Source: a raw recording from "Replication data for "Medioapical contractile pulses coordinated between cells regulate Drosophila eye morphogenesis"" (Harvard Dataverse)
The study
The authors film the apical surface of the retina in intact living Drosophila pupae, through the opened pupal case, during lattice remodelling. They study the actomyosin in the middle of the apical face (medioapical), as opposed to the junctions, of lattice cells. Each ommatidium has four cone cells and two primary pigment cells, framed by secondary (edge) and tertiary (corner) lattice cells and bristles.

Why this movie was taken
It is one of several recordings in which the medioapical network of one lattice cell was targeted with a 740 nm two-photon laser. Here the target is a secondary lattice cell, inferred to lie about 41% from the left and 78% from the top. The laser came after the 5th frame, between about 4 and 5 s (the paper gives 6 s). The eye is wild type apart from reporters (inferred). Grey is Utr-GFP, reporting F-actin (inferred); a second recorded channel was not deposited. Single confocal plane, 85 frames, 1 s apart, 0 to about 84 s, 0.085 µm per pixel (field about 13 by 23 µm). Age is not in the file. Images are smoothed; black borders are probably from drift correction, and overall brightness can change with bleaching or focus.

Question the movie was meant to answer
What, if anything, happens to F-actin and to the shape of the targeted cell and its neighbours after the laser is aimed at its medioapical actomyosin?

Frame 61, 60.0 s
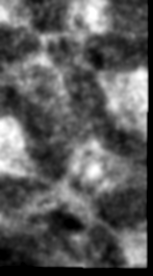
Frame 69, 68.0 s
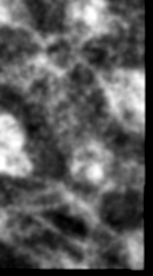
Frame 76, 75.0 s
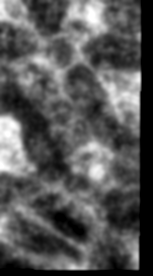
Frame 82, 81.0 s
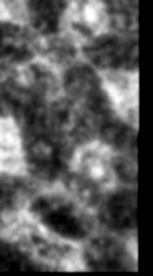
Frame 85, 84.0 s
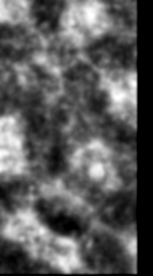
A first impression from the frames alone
The neighbour fills with F-actin late, after the target has been stretched. Seen: at 74-76 s this neighbour is dim and crossed by thin F-actin lines. By 79 s patches appear, and by 81-84 s a dense meshwork fills its apex with more than twice the earlier signal (from the notes). Lattice cells far above do not brighten with it. Inference: losing the target's medioapical network and being stretched alongside it may trigger actin assembly in the adjacent cell, a mechanically coupled response rather than wound closure in the target itself. An ordinary medioapical pulse or a local surface tilt could look the same. It occurs in the part of the movie with uncertain timing.

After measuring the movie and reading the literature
Cell beside a laser wound fills with actin
In one of six movies, a cell beside the laser-damaged cell fills strongly with actin late on; this looks most like a normal contraction pulse, whether the wound caused it is untested, and the late frames were probably taken more slowly than the labels say.

What cannot be tested comes first: there is no sham or unablated control, no z-stack and no myosin channel for this movie, so no cause can be assigned.

The lattice cell just below the wounded cell does fill with F-actin. Its mean signal is 57-74 until frame 78, then climbs steadily to 170 at frame 85, nearly threefold above frame 74, and is still rising when the movie stops. Signal starts along the edge facing the wound and at the left end, then spreads inward. Three of three upper lattice-cell regions, the bristle and two other regions beside the target stay level or fall. The target's upper rim brightens modestly and a region on the left brightens briefly, so the response is mostly, not wholly, confined to this cell. Its long edges approach from about 32 to 23 pixels by frame 82, after slight widening; its outer width ends where it was at frame 66. I read this as an ordinary medioapical pulse, which these cells are known to have (PMC12848579), but contraction is only weakly supported.

Timing is probably misleading. At frames 60-61 the image jumps. Thereafter each frame changes as much as 6-12 early seconds would produce. Either sampling slowed, so the rise took about a minute, or focus began to drift faster.

Could processing have made it? The record says single plane, but frame noise extrapolated from a check is lower after the break (about 0.007 against 0.019 of variance), which suggests more averaging or a projection there. That could explain the step at frame 61. It does not by itself explain a smooth rise in one cell 15 frames later, but a section drifting towards the apical cortex might; such plane changes brighten lattice-cell interiors by about 1.4-1.5-fold. The crop also cuts off tissue just below this cell, and the movie ends before any fall.

A rise of this size occurs in 1 of 6 movies. Eye_4_2 has a weak counterpart, 80 to 108 in the adjacent cell with three far lattice-cell regions level. Four movies have no clear counterpart. Window rises of about 1.4-2-fold occur far from wounds, over 50-80 frames, in three movies, though some are not lattice cells, and contrast is set per movie.

The source paper could not be opened; its title covers coordinated pulses. Medial-apical ablation in Xenopus reported strain around the ablated cell, not a neighbour's actin. What remains as new is one uncontrolled event. Repeated ablations with shams, z-stacks and myosin would decide it.

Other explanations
1. Focus change or local tilt (about 20%). For: breaks in the recordings brighten lattice-cell interiors (main frame 60/61: upper cell 73 to 113; Eye_4_2 frame 85/86: adjacent cell 108 to 152, far cell 80 to 112); lateral drift continues late (right border 4 to 15 px); the target's upper rim rises too. If the fast late change is focus drift rather than slow sampling, this gains weight. Against: three upper lattice-cell ROIs and the bristle stay level or fall, the cell to the lower right falls, and the rise follows one outline.
2. Wound- or stretch-triggered actin assembly in the neighbour (about 15%). For: the cell abuts the target; the target-side edge brightens first; edge spacing and outer limits widened slightly beforehand (31 to 34 px; 38 to 44 px, frames 66-75); Eye_4_2 gives a weak counterpart. Against: two other ROIs beside the target do not rise; 0 of 5 other movies has a rise this large; it comes minutes after the laser; no sham.
3. Repair-like build-up around the wound (about 5%). For: near edge bright. Against: the whole neighbour apex fills and the target stays dark.
Other (about 5%). Display gain, bleaching and repeated frames are excluded by level ROIs and continuous change.

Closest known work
Nearest opened: PMC12848579 (passages read): states that pulsatile medial-apical actomyosin in lattice cells from about 26 h is essential for their shape, citing the source paper. Same cells and behaviour; no ablation in the passages read. What would be new is only a causal link from one cell's ablation to a neighbour's pulse, which is untested here.
PMC6424563 (passages read): Xenopus medial-apical ablation with an F-actin probe; same operation; the passages report strain in the ablated and surrounding cells, not actin filling of a neighbour.
PMC4445457 (passages read): ventral furrow pulses interact between neighbours; different tissue, no ablation in the passages read.
PMC10737437 (source; could not be opened): title covers coordinated pulses.
PMC8908789 (could not be opened).
PMC11001887 (search abstract only): actomyosin strengthened during stretch in follicle cells; basal.

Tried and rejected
Gain or bleaching: rejected (level or falling ROIs). The 60/61 break as direct cause: rejected, since the rise starts about 15 frames later and is continuous.
A general filling of wound neighbours: eight-sector rings in five movies gave no consistent late rise. Limits: sectors mix several cells, and the ring in Eye_1_2 was centred on the bright bristle instead of the wound, so that movie was judged by eye.
Window scan: ratios are read only for the top-ranked windows; windows were not assigned to cell types, and the Eye_3_2 ones appear to lie on cone cells, so they are not a true pulse distribution for lattice cells.
Longer interval in Eye_4_2 after frame 60: not supported (0.0022-0.0030 per frame, as before); it has a break at 85/86.
Corrected on re-check: my earlier statement that the neighbour was not widened beforehand; it widened slightly.

